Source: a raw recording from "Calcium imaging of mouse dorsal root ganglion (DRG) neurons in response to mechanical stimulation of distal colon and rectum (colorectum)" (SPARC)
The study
The authors image mouse dorsal root ganglia (DRG) still connected to the colorectum, ex vivo in warm Krebs solution, to characterise sensory neurons responding to mechanical and chemical stimulation of the colorectum and map them across ganglia.

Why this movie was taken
It is one of many recordings collected to survey ganglia, mice and stimuli; nobody chose it for what it shows. T12 ganglion, male mouse, 20.1 weeks, saline group. VGLUT2 neurons express GCaMP6f (brighter when calcium rises); only a small share of a ganglion's neurons serve the colon. The stimulus, read from the file name, is probably graded colorectal distension (15 to 60 mmHg); onset times are not recorded. Left: widefield fluorescence, reduced in size. Right: same field, aligned, each spot's rise over baseline relative to its surroundings (black none, white 4%), lightly smoothed. This hides field-wide changes; focus shifts, movement or debris can light it up, and rings or crescents during shifts are probably dust. 174 frames, 0 to 30.2 s, one in 19 of 3300 kept, so brief events can be missed. Scale not recorded.

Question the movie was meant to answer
Do any neurons in this ganglion change their calcium signal during the recording, and if so where, when and for how long?

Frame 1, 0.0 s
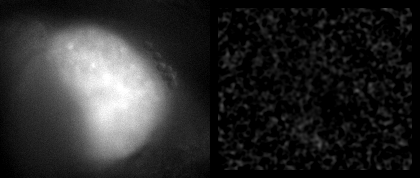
The T12 ganglion holds the cell bodies of sensory neurons whose peripheral axons reach, among other targets, the distal colon and whose central axons enter the spinal cord. When the colon wall is stretched, mechanosensitive channels in the nerve endings are known to depolarise them and trigger action potentials. Spikes that reach or invade the soma open voltage-gated calcium channels there, and the entering calcium brightens GCaMP6f, typically within tens to hundreds of milliseconds, then fades over roughly a second as calcium is pumped out or buffered. The recording asks which VGLUT2 neurons do this, probably during graded colorectal distension; since few of the ganglion's cells serve the colon, a response should appear as isolated soma-sized spots rather than a ganglion-wide glow.

At this moment no neuron is clearly active. GCaMP6f fluoresces throughout the ganglion, blurred by out-of-focus light from stacked somata, with a few somewhat brighter spots toward one end. Those could be neurons with more indicator or higher resting calcium, so brightness alone does not show firing. The change map holds only faint mottling, similar inside and outside the tissue, which fits noise. This looks like a resting baseline, although spiking too weak to clear that noise would go unseen.

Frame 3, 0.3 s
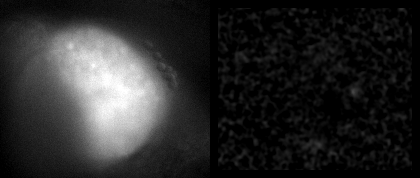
One neuron on the convex side of the ganglion, a little inside its edge, may have slightly raised calcium. A compact, roughly soma-sized patch of GCaMP6f signal stands out there at 0.2 s and holds its place at 0.3 s, while the noise around it changes from frame to frame. The rise is small, about 1%, as expected if a few spikes admitted a little calcium or if out-of-focus light from neighbouring somata dilutes a larger response. A trace of the patch was already present at 0.0 s, so my earlier reading of a pure resting baseline was too firm. It now emerges partly because the background noise has dropped, so its onset cannot be timed.

A fainter, more diffuse patch near the ganglion's lower end also persists, but does not clearly grow. The tissue has not measurably moved, though a slight focus change could still produce either patch. The other neurons show no clear change, and nothing yet links this signal to distension.

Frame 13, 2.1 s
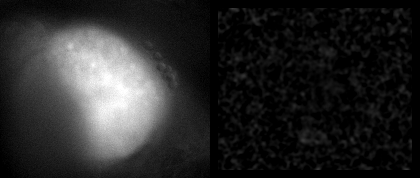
The convex-side neuron has no sustained calcium rise, but its signal briefly returns. Its patch sinks to about the noise level by 0.7 s, comes back in the same place at 1.2 to 1.4 s at nearly its first height, just under 1%, and is gone from 1.7 to 2.1 s. A small calcium load from one or a few spikes, cleared by pumps and buffers, could rise and fade twice this way. Recurrence in one spot makes a random noise peak less likely, yet each rise barely clears the noise, so I would treat this cell as a tentative, briefly active candidate.

The diffuse patch near the lower end weakens and is faintly visible again at 2.1 s without growing, so it is not evidence of a neuron firing. The brighter somata at the upper end keep their GCaMP6f brightness, which fits indicator content or resting calcium better than changing activity. Any other colonic afferents here are either silent, below detection, or not yet stimulated; the frames cannot say which.

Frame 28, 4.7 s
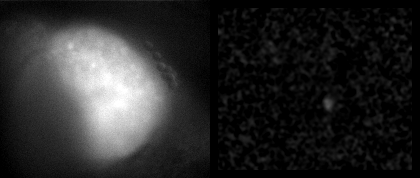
One neuron in the bright middle of the ganglion now shows the most convincing calcium rise so far. A soma-sized GCaMP6f patch appears there faintly at 2.4 s, strengthens at 3.0 s, sinks almost into the noise by 3.8 s, then returns at 4.2 s and is strongest at 4.7 s. Its return to the same place, clearly above the surrounding mottling, argues against chance noise. Two rises of this kind would fit two short spike bursts, with calcium partly cleared between them. The rise is still only about 1–2%, probably diluted by glow from neighbouring somata.

This cell lies farther from the convex edge than the earlier candidate, several soma widths away, so it is a different one; the convex-side cell gives only a trace at 3.0 s. A slight focus shift remains possible, though the ganglion shows no obvious displacement. A weak patch near the brighter upper somata, around 3.0 to 3.5 s, fades and is not convincing. Whether the central neuron is a colonic afferent responding to distension or is firing spontaneously cannot be told without the stimulus time.

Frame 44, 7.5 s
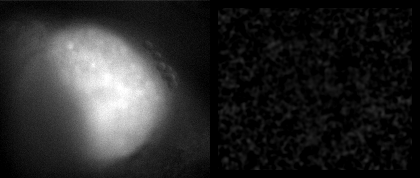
The central neuron's calcium rise now runs a full course, which supports real spiking. Its GCaMP6f signal stays near its height from 4.7 to 5.6 s, drops by 6.1 s, is barely a trace at 6.6 s and is lost in noise by 7.0 s. Such a plateau probably means that repeated spikes kept calcium entering as fast as it was removed. Once firing stopped or slowed, pumps and buffers would clear it over about a second. The ganglion holds its position, so a focus shift is a weaker explanation.

A second neuron, at or beside the brightest upper soma, probably fired briefly. A broader, fainter patch appears there at 5.2 s, weakens through 5.6 and 6.1 s, and is indistinct by 6.6 s. This quick rise and slower fall suit a short burst, and make the weak patch I dismissed there around 3.0–3.5 s more plausible. The two cells differ in onset, so nothing shows a common trigger, and neither can be tied to distension. By 7.5 s both are back near baseline.

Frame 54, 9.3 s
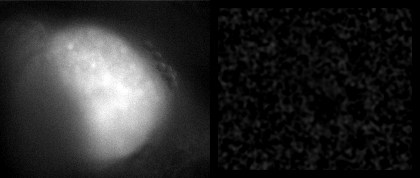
No neuron shows a new calcium rise that stands clear of the noise. The central neuron stays quiet after its earlier activity, with no patch returning, so its spiking has probably stopped or become too sparse to detect.

In the bright middle of the ganglion, about one soma's width of tissue stays empty of even the usual mottling from 8.7 to 9.3 s, so GCaMP6f there sits below baseline relative to its surroundings. It lies at the central neuron's own place, and the same spot was equally empty in the first 1.6 s, before that neuron fired. In the plain fluorescence its level has simply returned close to where it began. The cell is therefore probably back at rest, and its reference baseline was raised by including its active periods; nothing here shows calcium falling below rest. It follows that small rises in this cell would be hidden.

Beside the brightest upper soma, a faint, broad trace reappears at 8.7 and 8.9 s and is nearly gone by 9.3 s. It recurs where I suspected firing earlier, but is too weak to count as another burst. No shared response to distension is evident.

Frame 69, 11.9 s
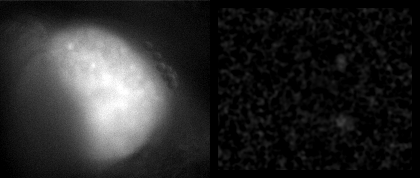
A neuron in the lower half of the ganglion, below the bright middle, probably begins to fire repeatedly. Its GCaMP6f patch is a faint trace at 10.1 s, distinct by 10.5 s, and still there at 11.9 s, when it is broadest. Calcium from one spike would be expected to fade within about this time, so continued entry is more likely. The rise is only about 1%, and its blurred outline suits a deeper soma or adjoining cells.

A second source, toward the upper part of the convex side, is active over the same seconds. It gives faint traces from about 9.5 s and becomes a compact, soma-sized patch by 11.9 s. It lies about four soma widths from the early convex-side candidate, so it is a different cell, still too faint to confirm.

The overlapping rises could reflect a shared input such as distension, though both flicker independently. The central neuron's place remains empty, as expected while that cell rests. From about 11 to 12 s the whole tissue slides by a few hundredths of a soma width. That might be the colon tugging on the preparation or mere drift; both patches began before it.

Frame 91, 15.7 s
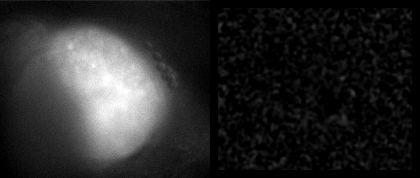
Two neurons probably fire short bursts, one after the other. The first, in the upper middle of the ganglion, shows a compact GCaMP6f rise of 1–2% at 12.6 s that weakens at 13.1 s and is gone by 13.8 s, as expected if calcium is cleared once spiking stops. The second is the convex-side candidate of the first seconds, active again in the same place: a trace at 11.9 to 12.6 s, a peak of nearly 2% at 13.1 s and a fall by 14.5 s. It stays faintly visible to 15.7 s, at times as a crescent. This return supports a real neuron there.

A third, smaller candidate just above it appears at about 14.1 s and holds near 1% through 15.7 s, so it is not a brief flicker.

The source in the upper convex side is lost by about 13 s. The broad lower patch fluctuates but has lasted over 5 s, which fits sustained firing in deep cells or slow focus drift. The empty zone in the middle is the resting central neuron. The convex-side rise starts as the tissue completes its slight slide, so movement or a stimulus step could contribute. Bright somata that are not responding barely change, however, and staggered peaks could mean different distension thresholds or independent firing.

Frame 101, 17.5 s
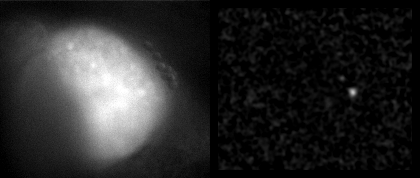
The neuron on the convex side of the ganglion now gives the clearest response so far and is probably firing a stronger burst. Its GCaMP6f signal fills in from the crescent to a compact spot by 16.2 s, holds at a low level to 16.9 s, grows at 17.1 s and jumps to about 3% by 17.5 s. Slow build-up, then steep growth, suggests sparse spiking that accelerates until calcium enters faster than it is cleared. The tissue slides back by a few hundredths of a soma width around 16 s and is then still, so the steep rise happens without movement and in this one soma. The small candidate just above it persists and is slightly stronger at 17.5 s.

A third cell, nearer the convex edge, brightens at 16.6 s and fades by 17.1 s, fitting a brief burst. The broad lower patch is last distinct near 16.2 s and disappears by 17.1 s.

The empty zone in the middle also disappears by 17.1 s, because the central neuron's own signal is climbing from its resting level. A rise there and a fall in the lower patch are separate changes, not a shared loss that would point to focus drift. Distension remains an unproven trigger.

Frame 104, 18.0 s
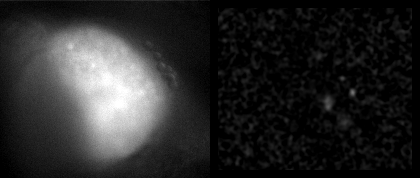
The convex-side neuron's burst has probably ended or slowed sharply, and its calcium is now being cleared. Its GCaMP6f signal barely changes at 17.6 s, then falls to nearly half its peak by 18.0 s without moving, much as expected when pumps and buffers outpace the remaining entry. The small candidate just above it stays almost level, so it may be firing sparsely, or it may simply be a slight local offset.

As that cell declines, calcium rises in the bright middle of the ganglion. A trace there at 17.5 s grows steadily to about 1% by 18.0 s. It occupies the place of the central neuron that was active near 3 and 5 s, so this is probably the same cell firing again; its elongated shape leaves room for an adjoining one. A fainter, broader patch below returns by 18.0 s where the broad lower patch lay from about 10 to 16 s, so it too is a recurring source rather than a new one, though still tentative.

A focus shift could dim shallow cells while brightening deep ones, but the small neighbour's steadiness and the still tissue argue against it. The staggered timing fits separate bursts, with distension still unproven.

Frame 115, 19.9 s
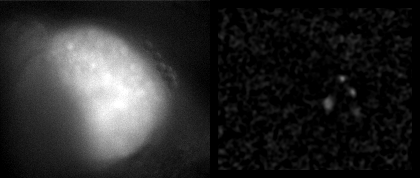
The convex-side neuron probably finishes one burst and starts another. Its GCaMP6f signal keeps falling to a trace at 18.3 s and is almost lost at 18.7 s, then recovers in the same place from 18.9 s to nearly 2% by 19.6 s, where it holds. The fall took roughly a second from the peak, consistent with calcium clearance, and the return needs fresh entry.

The central neuron stays raised throughout and is slightly stronger, so it is probably firing repeatedly; its rounder outline now favours one soma over two.

The small neighbour above the convex-side cell also persists and is brightest at 19.9 s. Since it stayed visible while that cell nearly vanished, I now favour a separate, sparsely firing neuron over a fixed offset.

The broad lower patch fades by 19.2 s; a faint trace at 19.9 s lies elsewhere, below the convex-side cell, and is unconfirmed.

From about 19.2 to 20 s the tissue slides again, in the same direction and as slightly as near 11 to 12 s. The convex-side rise began just before this, so the slide did not start it. Two similar slides about 8 s apart could be distension steps pulling on the ganglion, but that is a guess. Three cells active together could share such an input, although their time courses differ.

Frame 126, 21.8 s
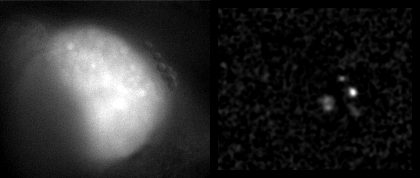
The convex-side neuron is probably in its strongest and longest bout of firing yet. Its GCaMP6f signal climbs from under 2% at 19.9 s to about 3% by 20.6 s, stays near that level to 21.5 s, then reaches the 4% ceiling at 21.8 s. The soma now stands out in the plain fluorescence too, at the same place. Staying high for over a second, longer than the earlier fall took, needs continued calcium entry, and the last step suggests faster spiking. The tissue has stopped sliding by 20 s, so this growth is not following movement.

The central neuron stays raised near 1–2%, so it probably keeps firing steadily. Its patch widens and becomes two-lobed by 21.8 s, so my preference for one soma was premature: two adjoining cells are again plausible.

The small neighbour dips after 20.2 s and recovers by 21.8 s. A patch below the convex-side cell, only a trace at 19.9 s, reaches about 1% near 21.3 s and stays above the noise, so a further, weakly active cell is probable. Prolonged, overlapping activity would suit a sustained stimulus such as distension, but does not prove it.

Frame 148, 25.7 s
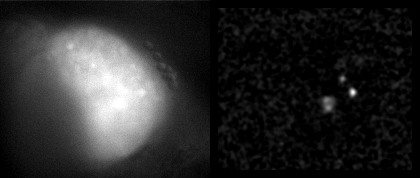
The convex-side neuron probably keeps firing through the whole interval, with its spike rate sagging twice. Its GCaMP6f signal stays at the 4% ceiling to 22.7 s, slips to just over 3% by 23.7 s, is back at the ceiling at 24.4 s, dips again near 25.3 s and recovers by 25.7 s. Earlier this cell nearly lost its signal within about a second, so such shallow dips suggest calcium entry slowed rather than stopped.

Below it, the weaker patch becomes more compact and peaks above 1% at about 22.9 s, then falls sharply by 23.7 s, which fits a short burst in a deeper cell. Above the small neighbour, a fainter patch of about 0.6% shows at 22.2 to 23.2 s. It lies where the upper convex-side source was seen up to about 12 s, so that source probably recurs.

The central patch barely changes and keeps two lobes, which favours two adjoining neurons firing steadily; the small neighbour persists too. The tissue slides back slightly from 24.3 to 25 s, about 5 s after it moved, yet the main signals continue, so they are not simply produced by its position. Distension remains a plausible but untimed trigger.

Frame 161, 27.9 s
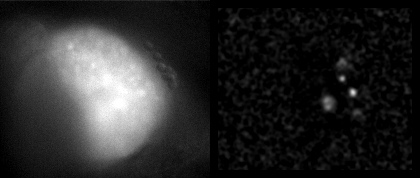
A source above the small neighbour, probably one neuron or a small group of deep ones, becomes active again. A GCaMP6f trace at 26.0–26.4 s becomes a broad patch by 26.9 s and gathers into a more distinct one of about 1% by 27.9 s. It lies where fainter patches showed near 10–12 s and again near 22–23 s, so a recurring cell is likelier than a new recruit. This gradual rise would suit sparse spikes adding calcium slightly faster than it is cleared. It begins while the tissue is still, before another slight slide starts at about 27.2 s.

The convex-side neuron stays high, between about 3 and 4%, easing to its lowest at 27.8 s, so it is probably still firing, perhaps more slowly. The small neighbour holds steady. The central patch also persists, but its lobes now sit inside one rounded outline. A single large soma, with its indicator-poor nucleus dimming the centre, is as plausible as the two neurons I favoured.

The patch below the convex-side cell rises again from about 26.9 s, more weakly than before. Several cells are now raised together, as a sustained distension might cause, but a shared trigger is still unproven.

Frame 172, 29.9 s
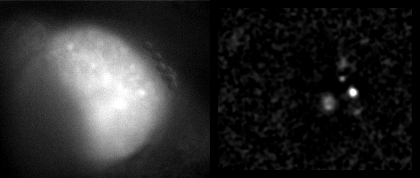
The convex-side neuron has probably sped up its firing again, reaching its largest calcium load yet. Its GCaMP6f signal climbs from 27.9 s, touches the 4% ceiling from 28.1 s and spreads at that level to 29.9 s. In the plain fluorescence, which is not clipped there, the soma ends about 12% brighter relative to its surroundings than in its quiet period near 8–11 s, against about 9% near 22 s. The earlier easing was therefore a dip, not the end of the bout. This cell has stayed raised for about 11 s since 18.9 s, so calcium entry must have kept matching or exceeding clearance.

Its small neighbour dims slightly over the same interval, which further supports two independently active cells. The central patch barely changes. The patch above the small neighbour stops growing but holds near 1%; its recurrence in one place favours a deep cell over focus drift. The patch below fluctuates just above the noise.

The tissue slides a third time from about 27.2 s, roughly 8 s after the second slide, and the climb begins during it. Bright somata that are not responding hardly change, so movement alone does not explain the climb; a distension step might drive both, but its timing is unrecorded.

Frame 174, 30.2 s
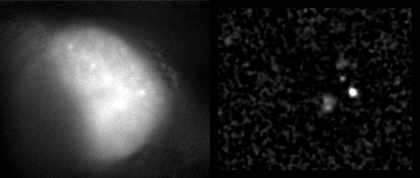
The convex-side neuron ends the recording with its calcium still high, so it is probably still firing. Its GCaMP6f signal stays at the 4% ceiling to 30.2 s, and the soma remains distinct in the raw fluorescence. The small neighbour, the source above it and the central patch also stay raised. The middle patch looks more ragged by 30.2 s, but noise rises across the whole map then, inside and outside the tissue, so this is no sign of changed activity. The patch below the convex-side cell sinks into noise.

The convex-side neuron is therefore the firmest responder: faint rises in the first seconds, a small one peaking at 13.1 s, a burst peaking near 17.5 s and a bout lasting over 11 s from 18.9 s. The central neuron is a probable responder in two episodes, from 2.4 to 6.5 s with a dip, and from about 17.5 s to the end. The small neighbour, raised from about 14 s, is also probable; the briefer, fainter sources remain tentative. Such lasting activity would suit sustained distension, but neither the trigger nor when these responses end can be known from this movie.

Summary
DRG neurons carry signals from peripheral tissues to the spinal cord. When spikes reach or invade the soma, calcium enters through voltage-gated channels and brightens GCaMP6f; pumps and buffers then clear it. In lumbosacral DRG this indicator resolved single spikes up to 4 Hz and fused into a raised level at 8 Hz (PMC6513768), so long plateaus here suit repeated firing. Most of the T12 ganglion's VGLUT2 neurons showed no detectable change. One convex-side neuron rose faintly in the first 1.5 s, to nearly 2% at 13.1 s and to about 3% at 17.5 s, nearly lost the signal by 18.7 s, then climbed from 18.9 s and stayed high, with shallow sags, to a maximum near the end. A central neuron was active from 2.4 to 6.5 s, with a dip near 3.8 s, rested, and rose again at the same place from about 17.5 s. A small neighbour rose from about 14 s. Distension could drive this, but so could spontaneous firing.

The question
Yes, partly answered. The convex-side neuron changes clearly: a small rise at 11.9–14.5 s, a burst from about 16 to 18.7 s peaking at 17.5 s, and a bout from 18.9 s to the end, over 11 s. It is absent at 7.5 s, distinct at 17.5 s, at the map's ceiling at 21.8 s and largest after 29 s, when its soma is about 12% brighter relative to its surroundings than near 8–11 s. The central source (2.4–6.5 s, then about 17.5 s onward) and the small neighbour (from about 14 s) are probable responders, both still raised at 30.2 s. Recurring faint sources above the small neighbour (near 10–12, 22–23 and 26–30 s), below the convex-side cell (from about 20 s) and in the lower half (10–16 and 18–19 s) are tentative, as are single brief rises at 12.6 and 16.6 s. Bright non-responding somata stayed nearly constant, so movement or focus does not explain the main signals. The trigger, cell count and response endings remain unknown.

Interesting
1. The whole tissue slides by a few hundredths of a soma width at about 11–12, 19–20 and from 27 s; the first two slides reverse after about 5 s. Published distension steps in a related preparation lasted 5 s (PMC6513768). Similar stepped shifts occur in one distension recording from another mouse, but not in this ganglion's shear recording. They might mark pressure steps. The convex-side neuron rises near all three, yet its 17.5 s burst falls between them. My confidence is low; a synchronised pressure trace would test it.

2. The convex-side neuron stays active far longer in its last bout than before. This could mean a slowly adapting afferent, a rising stimulus or ongoing spontaneous activity; the same spot also fluctuates, by up to about 2%, in the shear recording. The pattern is firm, the cause uncertain. Soma or axon recordings with repeated steps would separate these.

3. The three most persistent signals lie within about four soma widths of each other. They could be clustered afferents or cells coupled through satellite glia; such coupling has been reported in mouse DRG, but dye coupling of neurons to a neighbour's glia was absent at 3 months and found in only 3–23% of neurons at 8–24 months (PMC9916822). Their different time courses weigh against tight coupling. The central source is also broad and two-lobed, so it may be two cells or one large soma with a dim nucleus. Retrograde colonic tracing, gap-junction blockers and two-photon imaging would test these.

